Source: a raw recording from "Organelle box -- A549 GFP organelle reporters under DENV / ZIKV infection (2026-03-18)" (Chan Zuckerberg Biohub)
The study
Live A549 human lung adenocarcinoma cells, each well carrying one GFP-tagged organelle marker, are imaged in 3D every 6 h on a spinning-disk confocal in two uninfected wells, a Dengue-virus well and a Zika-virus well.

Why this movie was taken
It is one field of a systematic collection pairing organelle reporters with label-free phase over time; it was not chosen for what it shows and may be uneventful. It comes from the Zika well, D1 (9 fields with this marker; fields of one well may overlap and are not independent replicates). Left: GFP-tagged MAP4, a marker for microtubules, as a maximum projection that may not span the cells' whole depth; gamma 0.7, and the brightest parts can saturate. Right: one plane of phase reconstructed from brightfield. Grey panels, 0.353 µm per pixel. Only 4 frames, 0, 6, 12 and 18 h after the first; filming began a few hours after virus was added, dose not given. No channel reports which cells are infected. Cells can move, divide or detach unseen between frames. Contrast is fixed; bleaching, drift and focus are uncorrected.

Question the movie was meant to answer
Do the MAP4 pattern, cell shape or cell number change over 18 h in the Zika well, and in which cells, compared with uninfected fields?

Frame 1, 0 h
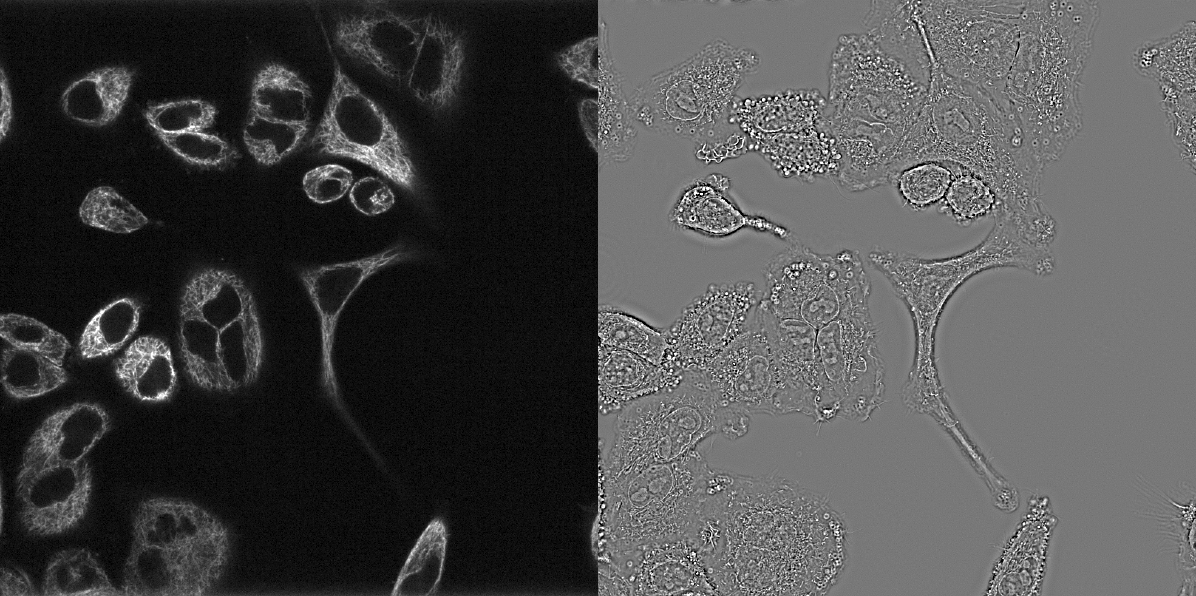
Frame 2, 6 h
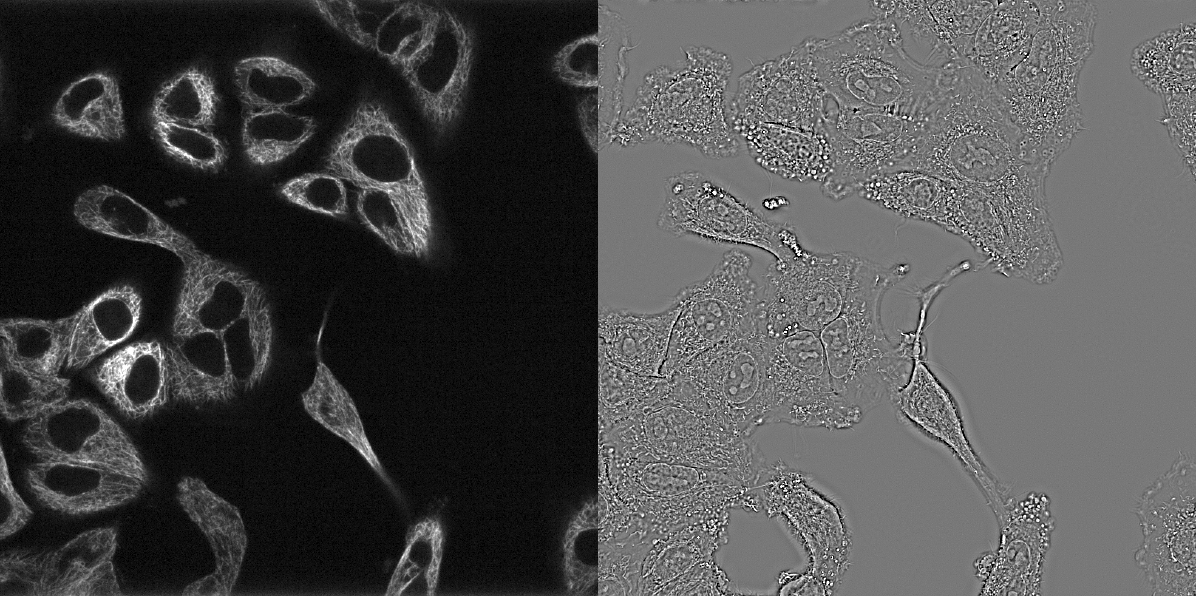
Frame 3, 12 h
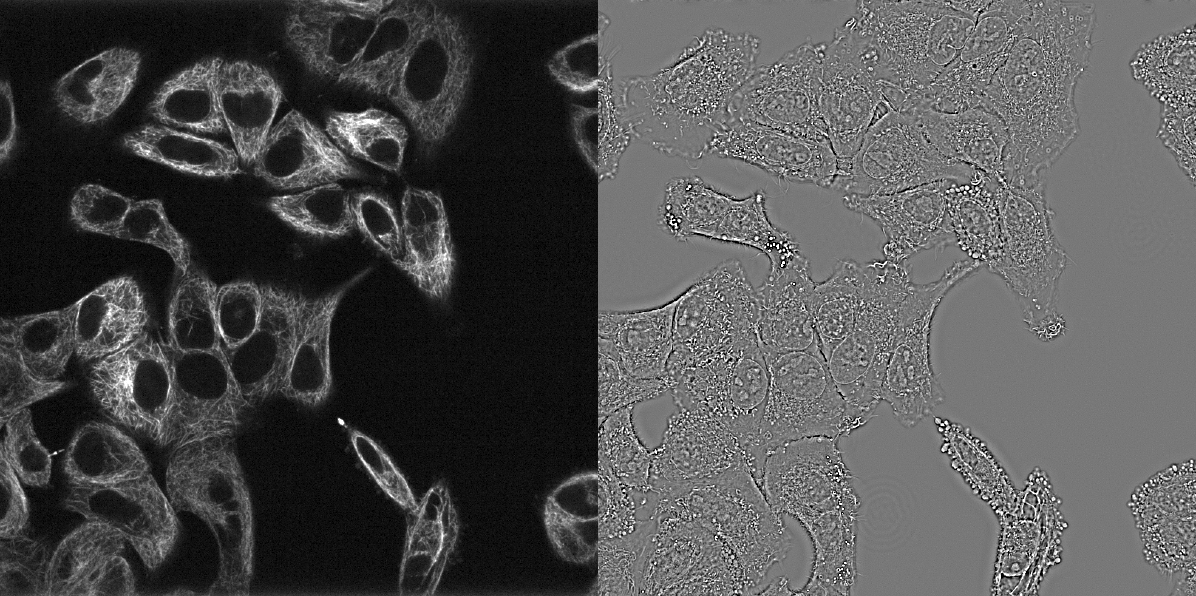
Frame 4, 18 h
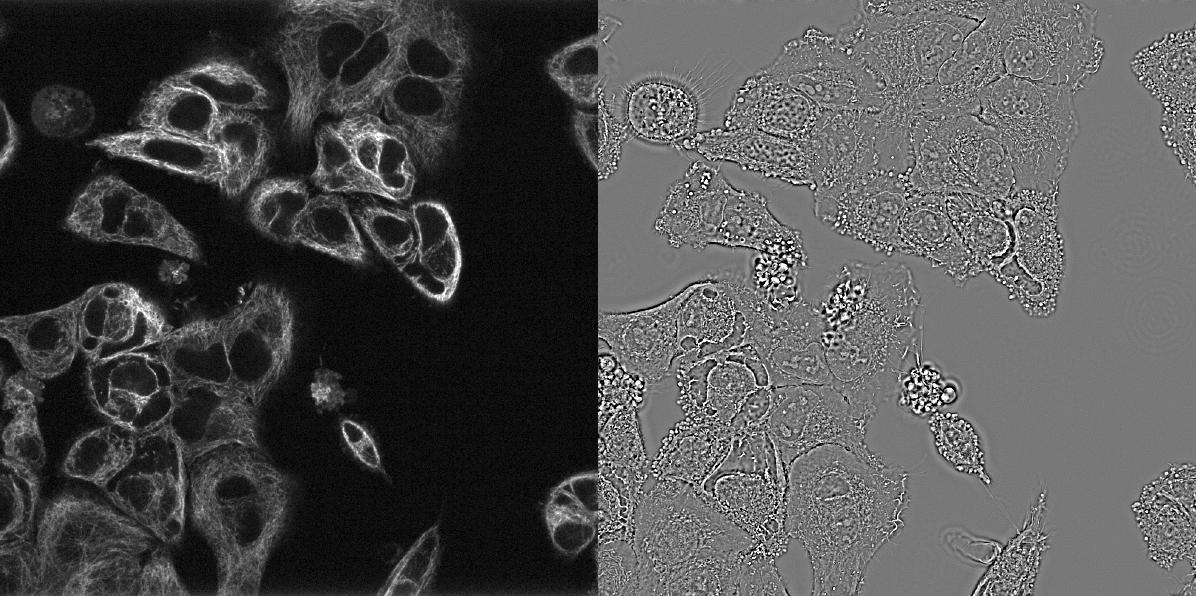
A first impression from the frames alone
Crescent-shaped MAP4-free compartments isolate a rounded, MAP4-rimmed cell centre within 6 h. Frames: at 18 h several attached cells hold sharply bounded spaces that curve round an inner body, with thin MAP4 rims on both sides. These large crescents were absent at 12 h. Known: Zika can cause ER-derived vacuoles and paraptosis-like death in other human cells, but entosis also leaves a crescent space around an inner cell. Inference: either the cytoplasm has split around a merged fluid compartment, leaving the centre as an island with its own microtubule shell, or neighbours have engulfed one another. The nested geometry differs from the many small round vacuoles usually pictured, so identifying the enclosing membrane would matter.

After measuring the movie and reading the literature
Clear crescents ring cell centres, Zika well
In all three fields viewed from one Zika-virus well, at least ten attached cells showed at 18 hours a large clear crescent between a rounded cell centre and a thin microtubule-lined outer shell, which was not seen in one Dengue and two uninfected fields; infection and the nature of the crescent are untested.

What the space is, and whether these cells are infected, could not be tested: there is no z-stack, membrane or ER marker, fluid tracer or infection stain.

What is seen is clear. At 18 h at least ten attached cells, in three of three fields viewed from the Zika well, have a smooth crescent between a thin outer microtubule shell and a rounded inner body, often with its own rim. None was found in two uninfected fields and one Dengue field. The count is by eye and unblinded, without a total cell count, and all Zika fields share one well. The change is therefore linked to the well, not yet to the virus.

Measurements support the shape in part. Main-movie pockets hold 24-45 grey levels of MAP4 against 134 in A2 cytoplasm six hours earlier, and crescents are smoother in phase (local SD 18-30) than the inner bodies (35-52) or 12 h cytoplasm (43). But pocket MAP4 exceeds empty background (13), and texture overlaps normal nuclei (22-31). A wall detector gave 6, 3 and 5 objects in Zika fields and none elsewhere at 18 h, yet also gave 3 in the Dengue field at 6 h, so it does not independently support ZIKV_6. A smooth-pocket detector failed, being highest in an uninfected field. Some dark compartments are probably nuclei.

Projection alone cannot explain the pattern: a maximum projection does not create holes, and the same nested walls appear in single-plane phase. It can superimpose rims from different depths.

The reader left open a split cytoplasm or engulfment. One isolated ZIKV_1 cell favours the first. Its one neighbour stays separate, it has one nucleus through 12 h, and at 18 h it contains a crescent round a granular centre. That is one of at least ten cells. Three others had one nucleus at 12 h but touch neighbours; in a ZIKV_6 group that had just divided, engulfment is not excluded. In the inner body of the ZIKV_1 cell no nucleoli are clear, so its nuclear content is inferred.

I favour a clear compartment inside single cells (about 75% as main cause), perhaps the known Zika ER-derived vacuolation (about 50%). Vacuolation is established in other cells, and in Zika-infected A549 a microtubule cage round nucleus and replication vesicles is reported (PMC13288479). What remains new is only the crescent-and-island geometry, and the unopened original vacuolation paper may already show it. The dataset record has no paper and says nothing of it. The z-stack, an ER-lumen marker with tracer, infection staining, blinded scoring of all 36 fields and 10-15 min filming would settle it.

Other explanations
1. Entosis or neighbour engulfment, about 12% as main cause. For: crescent round an inner body; crowded clusters; the textured second compartment of A2 could be a second nucleus; recent division in ZIKV_6. Against: the isolated ZIKV_1 cell (1 cell). Not excluded in the other cells.
2. Gaps between overlapping or retracting cells, about 8% as main cause. For: the right-hand cleft of the main movie looks partly intercellular; a Dengue field has a curved cleft at (205,320), without nesting. Against: continuous MAP4 rims around single cells.
3. Methuosis-like macropinocytic or other non-ER vacuoles: about one third of the vacuole reading; no tracer or ER marker, not testable.
4. A well effect unrelated to the virus, about 20%, compatible with any of the above: one Zika well, no infection channel.
5. Imaging artefact, about 2%: GFP projection and single-plane phase agree, selected cells only, saturated pixels below 0.1%.

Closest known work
Nearest opened: PMC13288479 (passages). Same: Zika, A549, microtubule cage around nucleus and clustered replication vesicles. Differs: no clear crescent in the passages read. Nearest opened for vacuoles: PMC6971992 (review, passages): ER-derived vacuoles and paraptosis-like death, summarising Monel et al. 2017; no crescent in the passages read.
PMC9555206 (passages): Zika vacuoles in human neural progenitors by EM.
PMC7508361 (passages): paraptosis-like vacuolation in Zika-infected myoblasts at 48 h.
Monel et al. 2017 EMBO J (PMC5470047 in a reference list): not opened; it includes time-lapse and may show this geometry.
PMC9267113 (abstract only): drug-induced methuosis in A549.
PMC9431523 (abstract only): Zika cytopathic effect in A549 by impedance.
PMC ids guessed from memory for Monel and Cortese were not available.
Left as new: only the crescent-and-island shape with microtubule rims in live A549 cells of a Zika well, and its appearance in most followed cells between 12 and 18 h.

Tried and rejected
Smooth-pocket detector: dominated by intercellular gaps, highest in uninfected2_0, rejected. Wall detector: separates conditions at 18 h by count but not across times, and does not independently support ZIKV_6. First ROI phase SDs included walls and did not discriminate; replaced by eroded local SD, which still overlaps nuclei. Entosis rejected for one isolated cell only. "Absent at 12 h" fails for one ZIKV_6 cell. No further test was run after the first hand-in, since the call limit was reached.

